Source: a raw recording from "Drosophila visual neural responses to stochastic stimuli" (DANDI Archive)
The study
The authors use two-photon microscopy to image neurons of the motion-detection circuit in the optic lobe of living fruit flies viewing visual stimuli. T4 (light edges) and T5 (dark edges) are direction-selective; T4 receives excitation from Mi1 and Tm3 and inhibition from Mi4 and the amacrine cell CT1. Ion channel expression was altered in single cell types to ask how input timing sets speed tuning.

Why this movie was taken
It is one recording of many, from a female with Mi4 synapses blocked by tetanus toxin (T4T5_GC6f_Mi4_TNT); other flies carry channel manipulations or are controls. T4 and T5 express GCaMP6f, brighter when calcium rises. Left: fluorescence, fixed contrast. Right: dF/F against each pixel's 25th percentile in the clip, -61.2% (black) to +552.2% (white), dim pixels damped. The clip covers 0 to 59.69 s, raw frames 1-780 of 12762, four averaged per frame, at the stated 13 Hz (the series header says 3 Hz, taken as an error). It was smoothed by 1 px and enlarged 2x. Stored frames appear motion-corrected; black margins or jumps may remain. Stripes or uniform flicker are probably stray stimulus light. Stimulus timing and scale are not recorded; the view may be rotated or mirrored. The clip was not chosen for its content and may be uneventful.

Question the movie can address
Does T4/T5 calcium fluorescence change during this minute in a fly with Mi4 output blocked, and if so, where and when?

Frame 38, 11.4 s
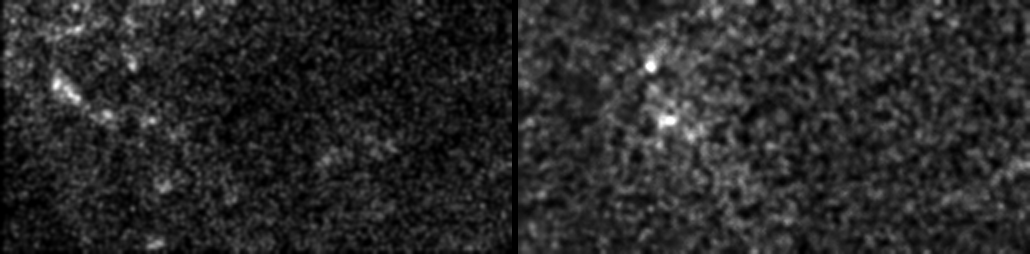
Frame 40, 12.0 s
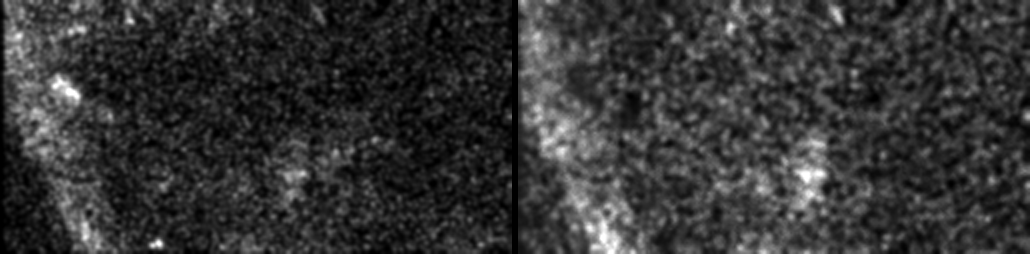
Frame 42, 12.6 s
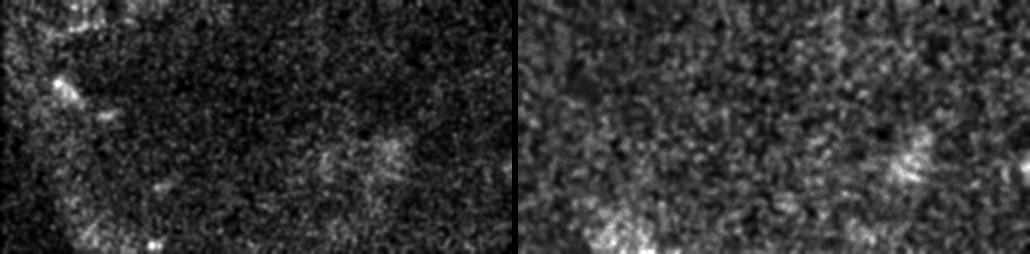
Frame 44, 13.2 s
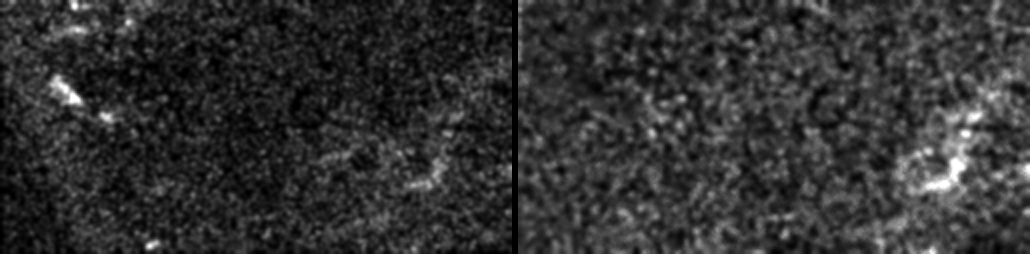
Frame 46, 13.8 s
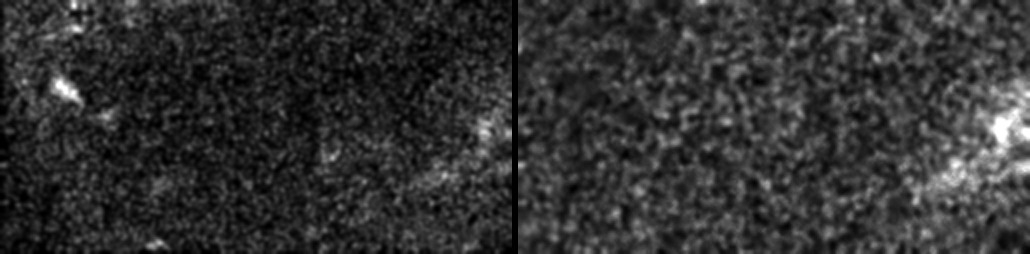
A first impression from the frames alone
Edges in opposite directions recruit neighbouring, mostly different processes despite Mi4 block. Frames: both outward waves fill the same oblique strip at the border (13.5-13.8 and 25.5 s). The inward light wave instead lights an adjacent row of border foci (33.5-34.2 s) and a different mid-field column (34.5 s). Known: T4/T5 subtypes with opposite preference end in adjacent lobula plate layers. Inference: direction-selective subtypes remain separable without Mi4 release, so other inhibition or excitation timing may be enough for coarse selectivity. Sharpness of tuning and effect of the block are not shown.

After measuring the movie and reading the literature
Opposite edge directions light neighbouring strips, Mi4 blocked
In one fly labelled as having its Mi4 neurons' output blocked by a toxin, inferred moving edges going opposite ways lit two neighbouring, almost non-overlapping strips of motion-detector tissue, but another band answered both directions, and an unmanipulated control fly shows similar strips, so this looks like normal fly anatomy.

First, what cannot be shown. Each direction and polarity occurs once, both outward waves precede both inward ones, there is no stimulus log, and nothing here verifies the Mi4 block. Interleaved repeats would settle whether direction or time separates the patterns, and cannot be had from this clip. The pattern is clear in 1 of 3 Mi4-TNT flies; the other two, both poor recordings for this test, do not repeat it.

Within that fly the pattern is real at the right border. T4 and T5 cells detect light and dark moving edges, and terminals with opposite preferences lie in adjacent lobula-plate layers (PMC7069908). Two waves run left to right and two mostly back, one of each pair with rising and one with falling stray light. Same-direction waves fill one strip with 6-7 times chance overlap; opposite-direction waves overlap no more than chance. Strips picked from light waves predict dark waves (indices 0.75, 0.83), and the reverse holds less sharply (0.35, 0.64). All 22 processing variants printed keep the four indices positive.

The claim of mostly different processes is too wide. A band at the left answers light edges both ways in the same pixels and ignores dark edges, as intermingled T4 dendrites in the medulla would (identity inferred). Over the whole field, opposite light waves share 800 px against 220 by chance. Two bright mid-field and bottom structures each answer mainly one wave, and whole-field direction maps agree only modestly.

A shift of plane is unlikely but not excluded. Strip baselines are flat across five quiet epochs, local shift is at most 0.2 px, and an injected 4 px shift is readily seen; axial sensitivity was not calibrated. Frame averaging, smoothing and display scaling cannot create strips 25 px apart.

The strips are not special to the genotype. The control fly has them as strongly (block r 0.73 against 0.75); 2 of 5 other flies give weaker, mixed results. Mi4 is listed as input to T4 and not T5, so only the light waves speak to it. They show coarse separation in one fly. Which mechanism preserves it is untested.

The nearest paper opened, PMC7069908, already reports the layering and that blocking Mi4 left directional behaviour intact; PMC8769539 images edge responses by layer. The source paper could not be read. What is left is a single-fly example. The hint that light-edge separation is weaker here than dark-edge separation, unlike in one control fly, nearly vanishes under some processing choices and should be treated as a lead only.

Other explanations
1. Axial shift between outward and inward epochs. Direction and time are confounded: both outward waves come first. The deciding test, repeats interleaved in time, cannot be run on this clip. Against it: strip baselines are flat over five quiet epochs (A 1.03-1.31, B 1.98-2.24, SEM 0.09-0.15); local shift is 0-0.2 px; an injected 4 px lateral shift drops landmark correlation from 0.81 to 0.53, so the check can see lateral movement; the left band answers in shared pixels in W1 and W3. Axial sensitivity itself was not calibrated, and a brief shift during a wave is not excluded. About 6%.

2. Edges covering different screen areas by direction, rather than direction selectivity. Stimulus not stored, so not testable directly. The left band and both strips are reached in both epochs. About 7%.

3. Noise, trial variability or region choice. Against: overlap 6-7 times chance for same direction and none above chance for opposite, 22 of 22 variants agree. For: one trial each, box chosen by eye. About 4%.

4. Stray light, 4-frame averaging, 1 px smoothing, clipping or the dF/F display. I used the fluorescence panel, inverted gamma and subtracted a per-frame median. Averaging blurs timing, not position; smoothing cannot separate strips about 25 px apart. About 2%.

5. Individually bright cells rather than subtype layers: likely for the W4 arbor and bottom W3 process, unlikely for the strips.

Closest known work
Nearest: PMC7069908 (opened), a review. Same: T4/T5 terminals are layered by direction with opposite directions adjacent, and blocking Mi4 or Mi9 was reported to have no effect on directional behaviour (it cites Strother 2017, which I did not open). Differs: behaviour, not terminal calcium in Mi4-TNT flies.

PMC8769539 (opened): two-photon GCaMP6f of T4/T5 terminals with light and dark moving edges, subtypes mapped to layers. Same method and pattern; the passages read do not concern Mi4 block.

PMC13211874 (opened): blocks C2/C3 and discusses Mi4, C3 or CT1 as suggested, possibly redundant, null-direction suppression. Mi4 not blocked in the passages read.

PMC5737883 (opened): names Mi4 only as T4 input. PMC5047565 (opened, a check, searched words gave no match; abstract read): four direction regions in the lobula plate. PMC5582866 (abstract only): T4/T5 use enhancement and null suppression.

Left as new: at most a single-fly terminal-calcium example in a Mi4-TNT-labelled fly.

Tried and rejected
Whole-field direction-map correlation: positive but weaker (all pixels 0.20, above the 95th centile of 0.11 but below the null maximum of 0.29; responsive pixels 0.39, sign agreement 75%) because the left band is non-directional. I then used a region chosen by eye, so region statistics are exploratory.

Rigid shift of the outward onto the inward pattern: best fits reach the edge of the search range (24-25 native px) with r 0.48 and 0.30, against 0.74 at 1 px for W1/W2. W3/W4 aligned best at 11 px horizontally (0.55), so same-direction strips are not identical.

Replication in the two other Mi4-TNT flies failed. Direct reports of T4 calcium with Mi4 blocked were searched for and not found in the open collection; this is a limited search.

